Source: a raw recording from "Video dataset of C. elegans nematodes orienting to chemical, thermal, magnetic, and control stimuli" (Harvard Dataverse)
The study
The authors filmed groups of wild-type C. elegans on agar in chemical, thermal or magnetic gradients or fields and in matching controls, to compare their movement strategies from tracked body centroids.

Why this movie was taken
It is one of many repeat assays, one movie each, not chosen for what it shows. Nominally 20-30 day-1 adult N2 worms were placed together in a droplet at the centre of a 10 cm agar square; they can crawl away only once it is absorbed, at an unrecorded time. Coils apply a 0.65 gauss field; its onset and direction in the image are unknown. Single greyscale USB-microscope view, no fluorescent marker; worms are small bright curves that merge when clumped and may leave or re-enter. About the central 36 mm is seen (roughly 56 µm/pixel, inferred). 360 frames, 5 s apart, about 30 min (inferred; no clock). Undulations are not resolved. Background subtraction dims static features and worms that stay put nearly throughout, and leaves dark halos around clumps. Fixed lines, scratches, dots and the dark square and cross are taken to be plate features, reflections or pen marks of unknown meaning.

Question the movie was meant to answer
How do the worms move and distribute over time from the release point in this field, and is any direction favoured?

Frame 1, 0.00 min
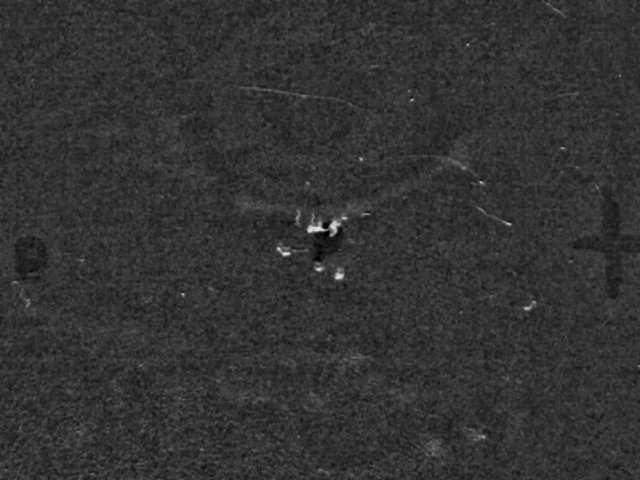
The system is a group of day-1 adult *C. elegans*, each about 1 mm long, released together on agar. A worm crawls by passing dorsoventral bends along its body: motor neurons alternately contract the muscles on opposite sides, and the agar's thin water film holds the body in its groove. Reversals and turns reorient it, and sensory neurons adjust how often these occur. In other work, worms taken off food first search locally with many turns, then make longer runs. Magnetic orientation has been reported to depend on the AFD sensory neurons (PMC4525075), but an attempted replication found no evidence for it (PMC5898909). The experiment asks whether a 0.65 gauss field biases how the group spreads.

At this moment the group is still mostly at the release point. Worms are merged into clumps around a dark central patch. The patch lies midway on the line joining the dark square and the cross, so it is probably a centre mark on the plate and says nothing about liquid. Surface tension may still be holding the worms there, though one frame cannot show whether the droplet remains. Two or three slender, worm-length curves extend from or lie beside the upper clump, and small groups sit a few millimetres away, so some animals have probably reached open agar. A short bright curve far to one side could be an early leaver or a plate feature. Merging prevents a count, and no directional preference can be judged yet.

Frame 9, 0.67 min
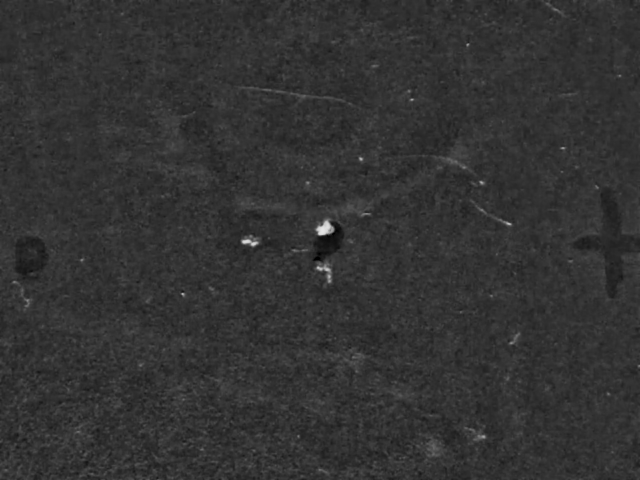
Most worms at the release point are drawing together while a few animals crawl on open agar. The upper group has contracted from a spread-out band into one compact knot, and the slender worms beside it can no longer be told apart from it. Below, one small group has shifted sideways to meet its neighbour. N2 worms are largely solitary on food in other work, so a residual water film pulling bodies together by surface tension is a likely cause. Worms turning back during local search could look the same.

The group on the side away from the cross has moved steadily outward, about 2 mm in 40 s, showing effective crawling. The bright curve far to one side was indeed a worm, not a plate feature: it stayed nearly in place for about 30 s, then reoriented and covered nearly 2 mm in the last 10 s, at 0.15–0.2 mm/s, a typical pause-turn-run sequence. These two travellers head different ways, too few to suggest a field bias.

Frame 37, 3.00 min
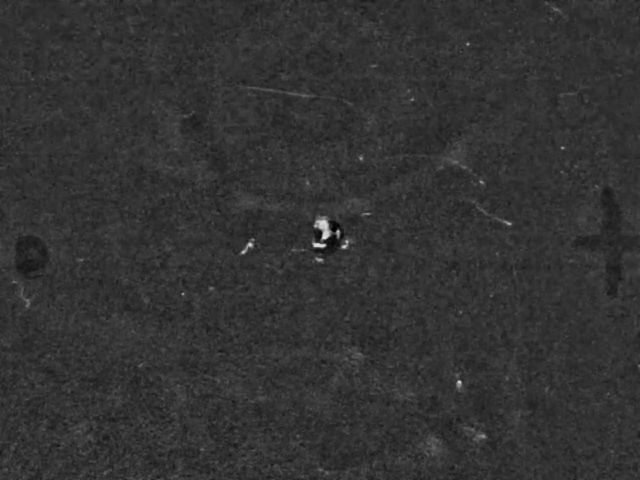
The clumped worms are loosening and rearranging, but few have dispersed. The tight knot opens and sends a strand down the patch's edge, breaks into pieces, briefly gathers into a band, then separates again. Most of the lower group has moved up into the patch, while one or two worm-sized bodies now sit at or just beyond the rim facing the cross. Active crawling probably drives these shifts. A leftover meniscus could keep the worms near the release point, though local search or mutual contact would also hold them there, and subtraction may hide still animals.

The group away from the cross has halted, changing shape within about half a millimetre, so its earlier outward run was a short bout. The distant worm first headed toward the cross's side, turned back, ran at a little over 0.2 mm/s for about 15 s, then slowed almost to a stop. Its hooked postures suggest reorientation. It ended no farther from the release point, which fits frequent turning and gives no evidence of a favoured direction.

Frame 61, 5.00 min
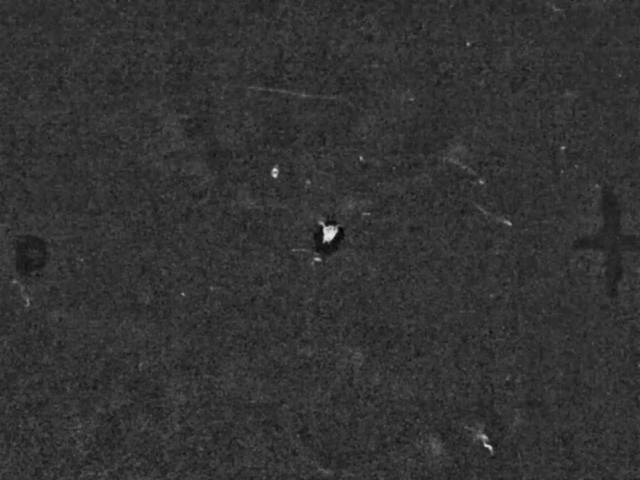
The worms at the release point have gathered back into one cluster, so their earlier loosening was not the start of dispersal. The animals at the rim facing the cross and the separated lower group rejoin the main mass within about 40 s. It then keeps reshaping and tightens, with narrow body ends projecting at 5 min. These worms are probably bending and pushing while a remaining water film pulls them together, though mutual contact or local search could also hold them.

Outside, crawling works well. The "group" away from the cross is probably one worm: it is about 1 mm long and travels as a slender body. After pausing, it runs at about 0.1 mm/s, doubles back briefly, then stops in a compact, probably tightly bent posture, having circled the release point rather than moved farther away. The distant worm rests for about a minute, then runs at 0.13 mm/s and slows, ending roughly 3.5 mm farther out. Their different headings still reveal no favoured direction.

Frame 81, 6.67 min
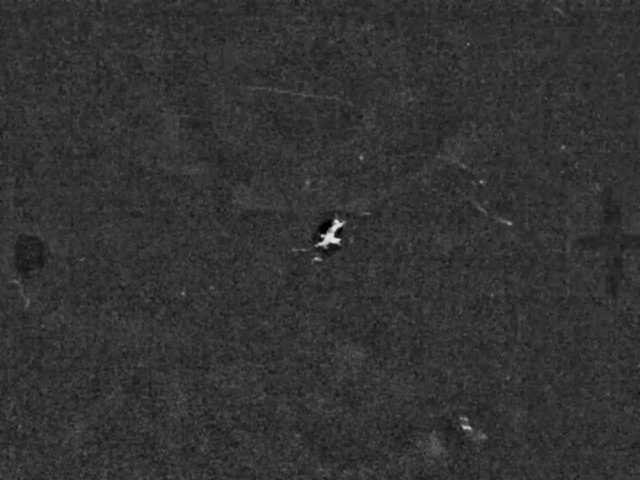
The release point is still holding its worms, and it has regained one of the two travellers. The worm away from the cross straightens from its compact posture, turns back and crawls to the clump's upper rim, touching it by about 5.7 min. Meanwhile one of the clumped worms reaches out past the near rim at 5.2–5.3 min and is drawn back or returns by 5.8 min. Identities are lost once the bodies touch, but the traveller came back under its own power from open agar, so turning back, not only capture by liquid, keeps worms here.

The clumped worms stay active: the cluster curls into a loop, pushes out several arms, then stretches to about 2 mm with tapered body ends reaching the patch rim. They are probably bending against one another without gaining enough grip or freedom to leave. Leftover liquid or mutual contact could restrain them.

The distant worm backtracks slowly, hooks, then reverses part of that path, finishing about 1.5 mm nearer the release point. This is reorientation in place, not directed travel, and gives no evidence of a field-guided heading.

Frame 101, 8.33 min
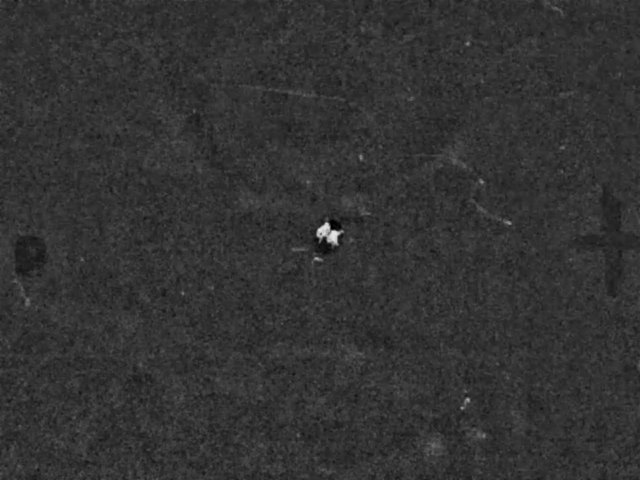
The worms at the release point remain held together but active, and none is seen leaving. Over about a minute they pull in their projecting ends and pack into a smooth mass a little over 1 mm across. Within the next 35 s they reopen it into two lobes joined by a narrow bridge, with body ends protruding again. Probably the bending bodies push outward while a thin liquid film, or simple contact, draws them back; the cycle shows confinement rather than paralysis.

The distant worm crawls slowly sideways, then makes a brief run at about 0.1 mm/s toward the release point, folds up, backtracks and turns again. It finishes only about 1 mm nearer, some 12 mm out. Such frequent turning resembles local search and shows no sustained heading in the field.

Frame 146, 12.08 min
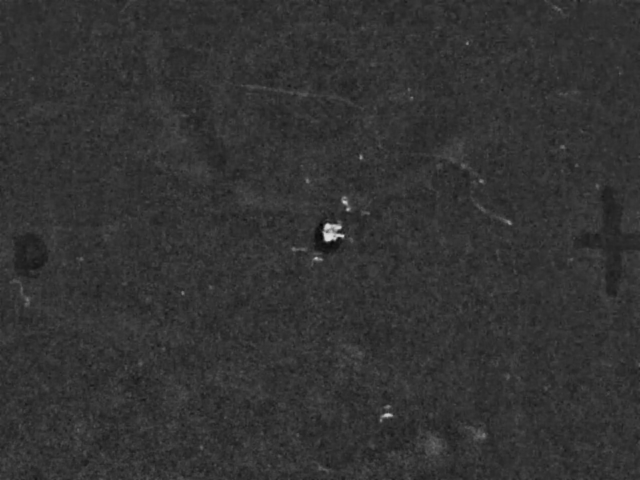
The hold on the clump is now being broken: at least one worm has probably pulled free. After changing shape without losing members, the cluster puts out a narrow, body-like projection at about 10.2 min on the side opposite the distant worm, and ends keep protruding there. Between 11.5 and 12.1 min a separate, looped body about 1 mm long appears beyond that rim, nearly 2 mm from the cluster's centre. The leaver probably gained enough traction on drier agar to overcome the film or the contact with its neighbours; its loop suggests it is already turning. The remaining worms also shift toward that side, so retention may be weakening there, though whether liquid remains is still unseen.

The distant worm alternates runs and turns. It travels mostly sideways at about 0.08 mm/s, doubles back about 2 mm, runs again at similar speed, then creeps. It ends about 10.5 mm out, roughly 1.5 mm nearer. One departure and one meandering track show no favoured direction.

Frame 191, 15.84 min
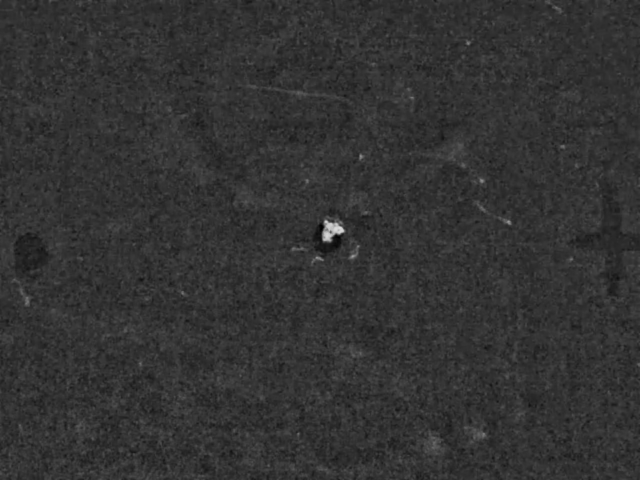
Worms are leaving the clump, but escape is easily reversed. The animal that broke free crawls about 2.5 mm around the clump's outer side in 40 s, roughly 0.07 mm/s, turns back at about 12.9 min and is against the cluster again by 13.1 min, so the earlier departure did not show lasting release. The remaining worms keep projecting and withdrawing their ends. By 15.2 min one slender body lies apart from the mass within the patch; it moves beneath the mass toward the cross side and by 15.5 min, probably the same animal, it is on open agar beyond that rim, where it lingers as a curved worm. The film may be thinning, but worms that reach open agar and then return suggest that turning back also keeps the group together.

The distant worm runs sideways and outward at about 0.2 mm/s from 12.4 to 12.8 min, rests for half a minute near the edge of view, creeps about 2 mm inward, then turns outward again and leaves view just after 14.4 min. Such fast running between long pauses shows that a free worm is limited by how often it stops and turns, not by its top speed. No sustained direction emerges.

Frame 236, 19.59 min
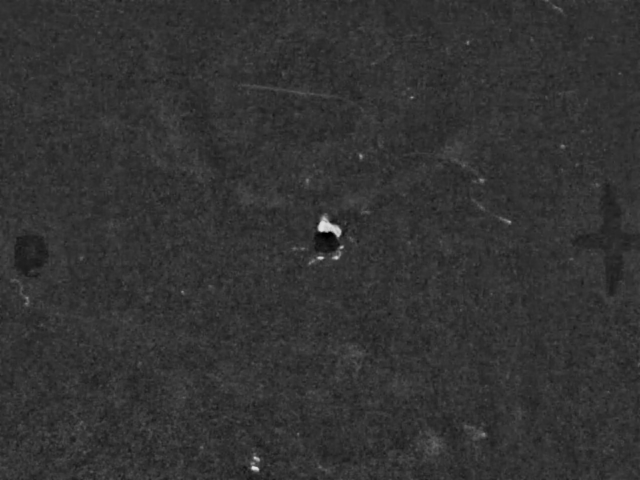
The worms at the release point still form a cohesive but active cluster, and single animals now go out and come back. The worm beyond the rim facing the cross crawls up that flank, briefly at about 0.2 mm/s, pauses, and reaches nearly 4 mm from the patch at 16.4 min. It then turns round and touches the clump again by 16.75 min. It was free on open agar for over a minute, so its return was by crawling, probably the frequent turning of local search or attraction to contact, and not by liquid pulling it in.

The clump meanwhile extends a slender body across the patch, pulls it in, then opens into loops at 18.0–18.3 min and tightens again. At 18.4 min a worm peels off the cross-side flank and crawls along outside the lower rim to a motionless, bar-like object, which it overlaps from about 19.1 min. It then reverses, and at 19.6 min it is back at the cross-side rim close to the mass.

A worm also enters at the edge of view at 19.0 min, about 13.5 mm out, creeping inward by about 0.5 mm in 35 s. It may be the lost traveller, but its identity is unknown. No direction is favoured.

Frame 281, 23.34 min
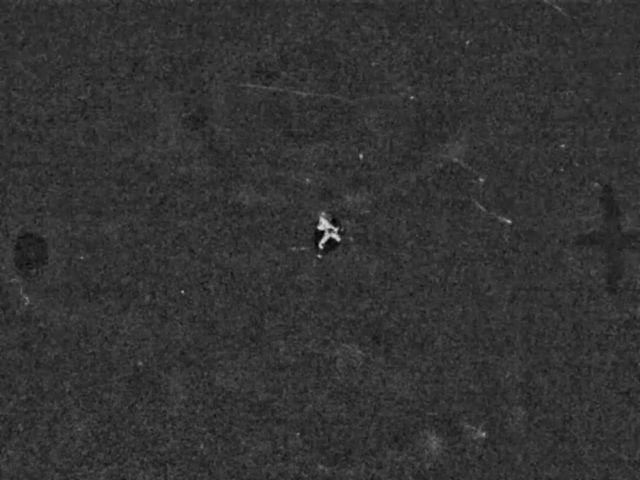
The release-point worms remain together while a lone animal roams freely, so whatever limits dispersal acts mainly at the clump. The worm near the edge of view lingers for most of a minute, then crawls sideways and runs inward at roughly 0.15 mm/s. It curves across about 6 mm from the patch at 22 min, its closest approach, then turns and runs back outward at a similar speed, leaving view by 23.3 min. Coming inward and then going out again fits runs broken by reorientation, not a sustained field-guided heading.

The clump packs into a mass about 1 by 1.4 mm at 20.8 min, then loosens. One worm slips off the flank away from the cross at 21.1 min, arcs about 1.5 mm toward the upper side and has rejoined by 21.6 min. The mass ends as a branched figure about 2 mm long, probably several worms extending while still touching. A bar-like object outside the lower rim stays motionless until a body stretches from the clump and touches it at 22.5–22.6 min. A worm-like body bends there for about half a minute, and by 23.3 min only a dot remains. The bar could be a sluggish worm roused by contact and gathered up, or a mark that a worm disturbed.

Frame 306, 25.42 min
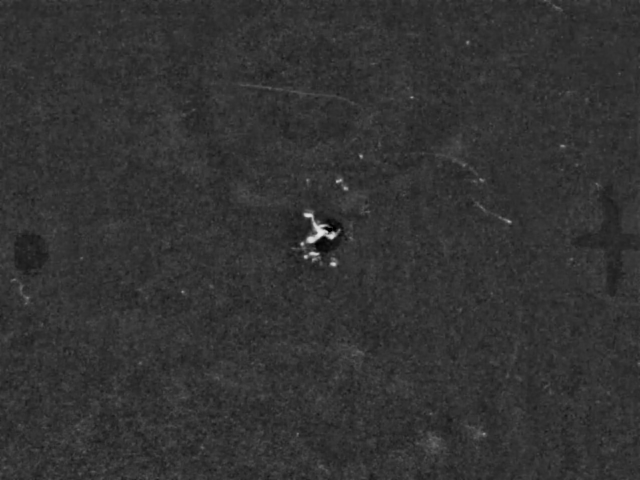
The clump is now shedding worms on several sides, the strongest sign so far that its hold is weakening, though the main mass remains joined. At 23.8 min a worm leaves by the lower, cross-side rim, moves about 2 mm out as a faint curved body and is lost from view by 24.3 min. At 24.0 min the mass pushes an arm of bodies past the upper rim, whose end breaks off as a separate worm. By 24.75 min two worms are 3–4 mm above the patch. One turns back and rejoins the clump at about 25.0 min. The other loops toward the cross side and returns to almost its starting place by 25.4 min, without rejoining: out-and-back crawling of the kind expected from local search.

At 25.4 min several separate bodies also lie below the patch, and the mass has shifted across the rim away from the cross, stretching an arm onto open agar. Thinning of any remaining film would probably let bending bodies gain traction, though looser contact or longer runs could also contribute. Separations on opposite sides show no common heading, and the return of earlier leavers means this dispersal may not last.

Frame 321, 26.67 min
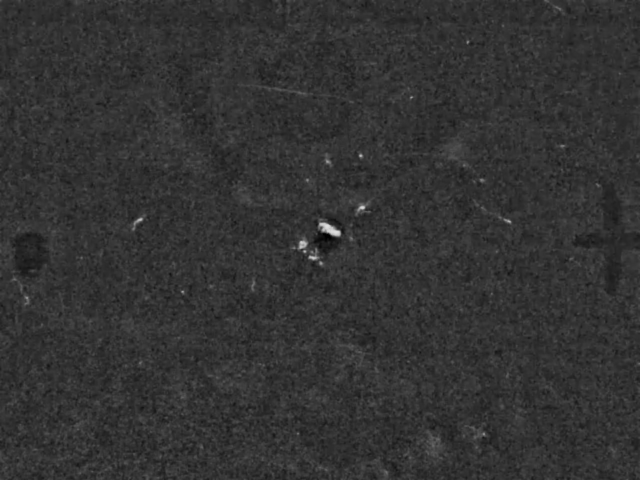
Dispersal has become real: one worm leaves the clump and keeps going. At 25.5–25.7 min a worm ventures about 3 mm out on the flank away from the cross and turns back to meet an outstretched arm. From that meeting a single body is separate, about 3.5 mm out, at 26.0 min and runs away from the cross to about 10.5 mm by 26.67 min, averaging 0.2 mm/s. Its first 25 s, at about 0.26 mm/s, are the fastest crawling so far, though the distant worm had already reached about 0.2 mm/s; it then slows and bends, so it may be about to turn. In other work, worms off food leave local search after about 15 min (PMC4358340), though only about half switch abruptly (PMC12310198). The time since food is not recorded here, so this shift could contribute alongside a thinning film.

A second worm leaves the upper side at 25.9 min and sweeps around the same flank at about 0.2 mm/s, 4–6 mm out, circling to below the patch instead of running away. A third has moved about 4.5 mm above the patch. The remaining mass withdraws its arms into a compact block about 1.4 mm long, smaller than before because worms have left, packed tighter, or both. Another worm bends along the lower rim, and one lies 2–3 mm out on the cross side. A single long run does not establish a favoured direction.

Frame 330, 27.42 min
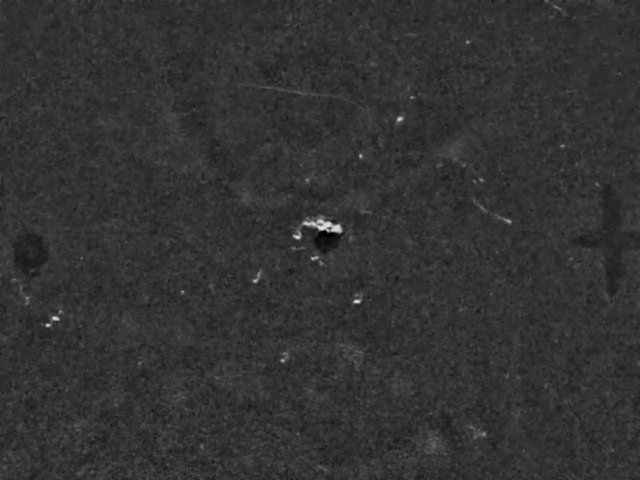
Dispersal is now a group event: about five separate worms are on open agar while the main clump stays joined. The fast leaver did turn, as its bend suggested. It veers sideways, then resumes outward to about 16 mm, averaging at least 0.16 mm/s. A second worm, about 4 mm above the patch, runs out to nearly 8 mm while curving toward the cross. The worm resting on the cross side disappears after 27.0 min, just before one runs down that flank, probably the same animal. Another follows a looping path below, and at 27.3 min a worm leaves the flank away from the cross. These longer runs fit both a weakened film and a shift from local search toward ranging.

The clump still cycles: it extends a chain along its flank, packs together, then stretches into a roughly 3 mm line of touching bodies ending in a hook. Most bodies now lie along the patch's upper edge. Headings diverge, so this release shows no shared field-guided direction.

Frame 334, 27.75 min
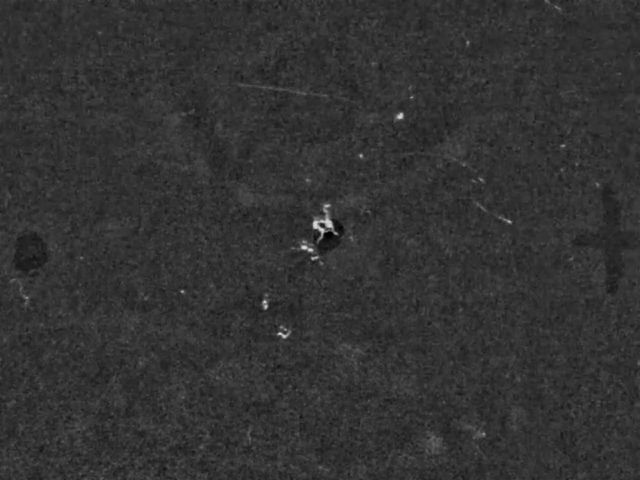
Worms on open agar are now ranging fast, at about 0.2 mm/s or slightly more, while the remaining clump still cycles. The early leaver runs out of view on the side away from the cross, so its run was sustained after its one detour. The worm from the looping path straightens into a steady outward run, fading near the end. The animal that came down the cross-side flank sweeps about 4.5 mm beneath the patch, circling the release point rather than leaving it.

Not all run on: the worm 4–5 mm out on the flank away from the cross travels outward, swings inward, then backs up about 1 mm, probably a reversal. The worm near 8 mm above the patch has paused.

The clump's hooked end detaches as a worm, which crawls about 1 mm to the animals at the lower rim. The rest contracts, then opens into a loop with three projecting bodies. Several runs now lead away from the cross, but so few, curving tracks cannot establish a field bias.

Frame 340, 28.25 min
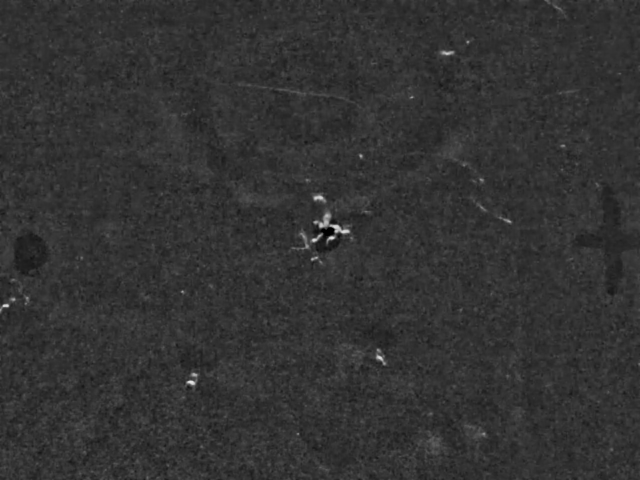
Several worms are now in sustained ranging, but they run in different directions. Below the patch, the worm that had backed up turns and heads toward the cross side, then curves outward, at about 0.25 mm/s. That makes its reversal a reorientation before a run. The worm that had been sweeping beneath the patch goes the opposite way at about 0.2 mm/s, reaching 11 mm out, so its circling has become departure. The paused worm above the patch resumes outward to about 12 mm, bending toward the cross side, and another probably crawls out of view below. A worm appears at the edge away from the cross, possibly the early leaver returning.

The clump stretches toward the lower rim, partly contracts, then opens into a branched figure with bodies pointing several ways. One worm separates about 2 mm above the patch centre, while bodies at the lower rim probably rejoin. Contact is looser, perhaps as any film thins. Runs toward the cross side now weaken the earlier hint of a bias away from it.

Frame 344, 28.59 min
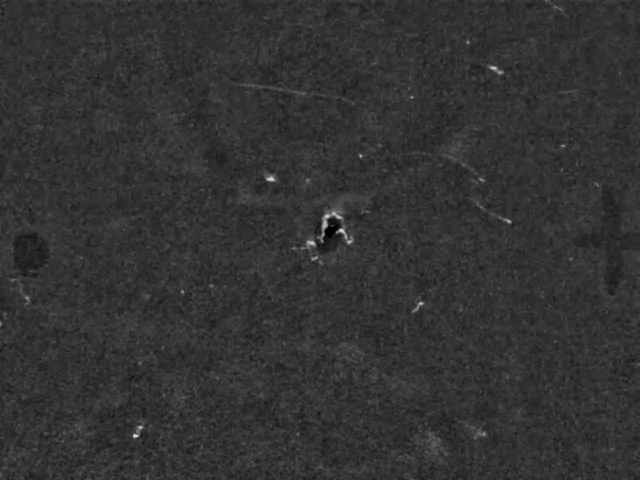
The clump has lost another worm, and those on open agar keep ranging on separate headings. The animal just above the patch starts slowly, then runs at about 0.2 mm/s to 4.5 mm out, away from the cross, so this separation was real. The worm below on that side continues outward at a similar speed to about 15 mm, while the upper worm crawls toward the cross side at roughly 0.14 mm/s. The other worm below hooks, then runs up toward the cross side, speeding to about 0.25 mm/s but ending nearer the patch (6.5 mm), so its outward curve was brief: ranging still includes turns.

The remaining worms retract their arms, then string out into a thin arch about one body wide along the upper patch, probably at least four animals. They may be held end to end by contact or by a residual film, neither of which can be seen. A short bar and a line near the lower rim do not move while worms crawl past them, so they are probably marks or debris and not animals left behind. Headings still diverge, showing no clear field bias.

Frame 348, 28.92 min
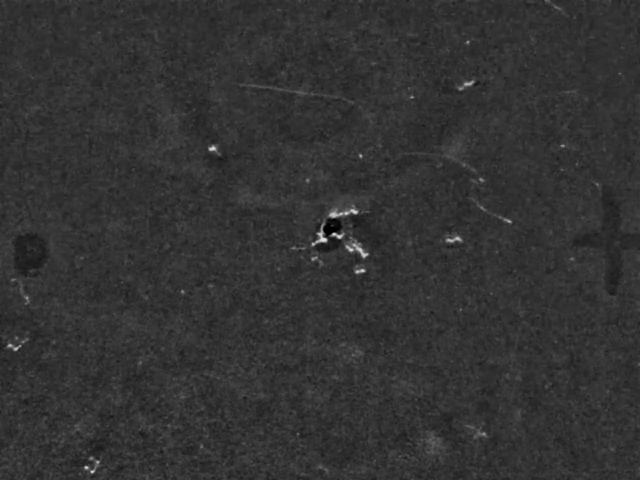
The clump is splitting apart: a cross-side arm has become a detached group while other worms remain touching. The arch first packs along the opposite flank, leaving one worm separate. By 28.92 min probably two or three bodies lie close together about 2 mm out. Another worm probably leaves the lower rim and crawls beneath the patch toward the same side at about 0.15 mm/s. The worms still joined open again, stretching along the upper and lower rims. Bodies escaping on several fronts fit a weaker film or looser contact, but earlier returns to the clump mean these separations may not last.

The ranging worms show no shared heading. The recent leaver runs to 8 mm out, away from the cross, at about 0.18 mm/s. The worm below reaches about 18 mm. The cross-side worm arcs around the release point at about 0.2 mm/s, staying near 7 mm. The upper worm almost pauses for 10 s, then turns back inward. A worm also comes in from the edge away from the cross, perhaps a returning leaver. Outward runs mixed with turns and returns argue against strong field guidance.

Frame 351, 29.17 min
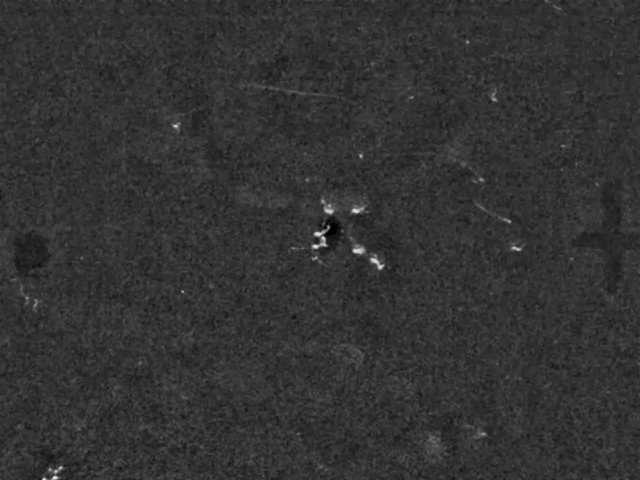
The former clump has broken into several separate groups, with bodies letting go on most sides within 15 s. By 29.0 min the upper chain has split into two pieces. They stay apart while the remaining bodies gather along the flank away from the cross, where a hook and loop show they are still bending. The detached cross-side group stays free; the worm beneath the patch probably joins it, and it moves outward and divides in two, its leading part about 3 mm out. The bodies probably now have enough traction to overcome any film or contact, but worms still meet and pause together.

The ranging worms still diverge. The arcing worm turns this into an outward run toward the cross at about 0.23 mm/s, reaching 10.5 mm, while the recent leaver goes the opposite way at about 0.17 mm/s to a similar distance. The upper worm's inward turn was brief: it moves outward, then bends inward again. The worm that entered at the edge turns sideways, and the one below begins leaving view. Opposed runs still favour no direction.

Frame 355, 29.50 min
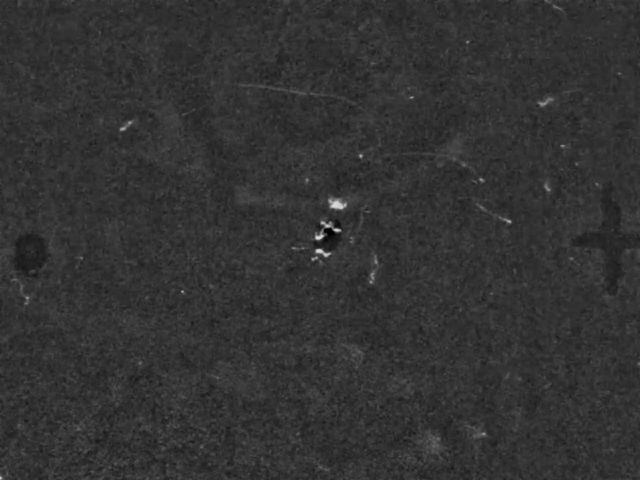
The former clump is regrouping as well as splitting, so worms leaving it do not simply disperse. The two upper pieces crawl together within about 10 s, then fold into one compact knot 1 mm wide and clear of the patch, so their separation was temporary. The inner part of the cross-side group probably returns to the patch, where a body appears on that rim as the group vanishes. Its leading part stalls about 3 mm out, stretches and dims. The remaining worms open into a branched figure, leaving a wavy body separate along the lower rim. Rejoining on open agar suggests contact or turning back, not only droplet liquid, helps hold worms together.

The ranging worms still turn. The one running toward the cross swings sideways near 13 mm, while the upper worm reaches 14 mm at about 0.15 mm/s. The recent leaver continues the opposite way at 0.14 mm/s, and two others leave view on that side. No shared heading emerges.

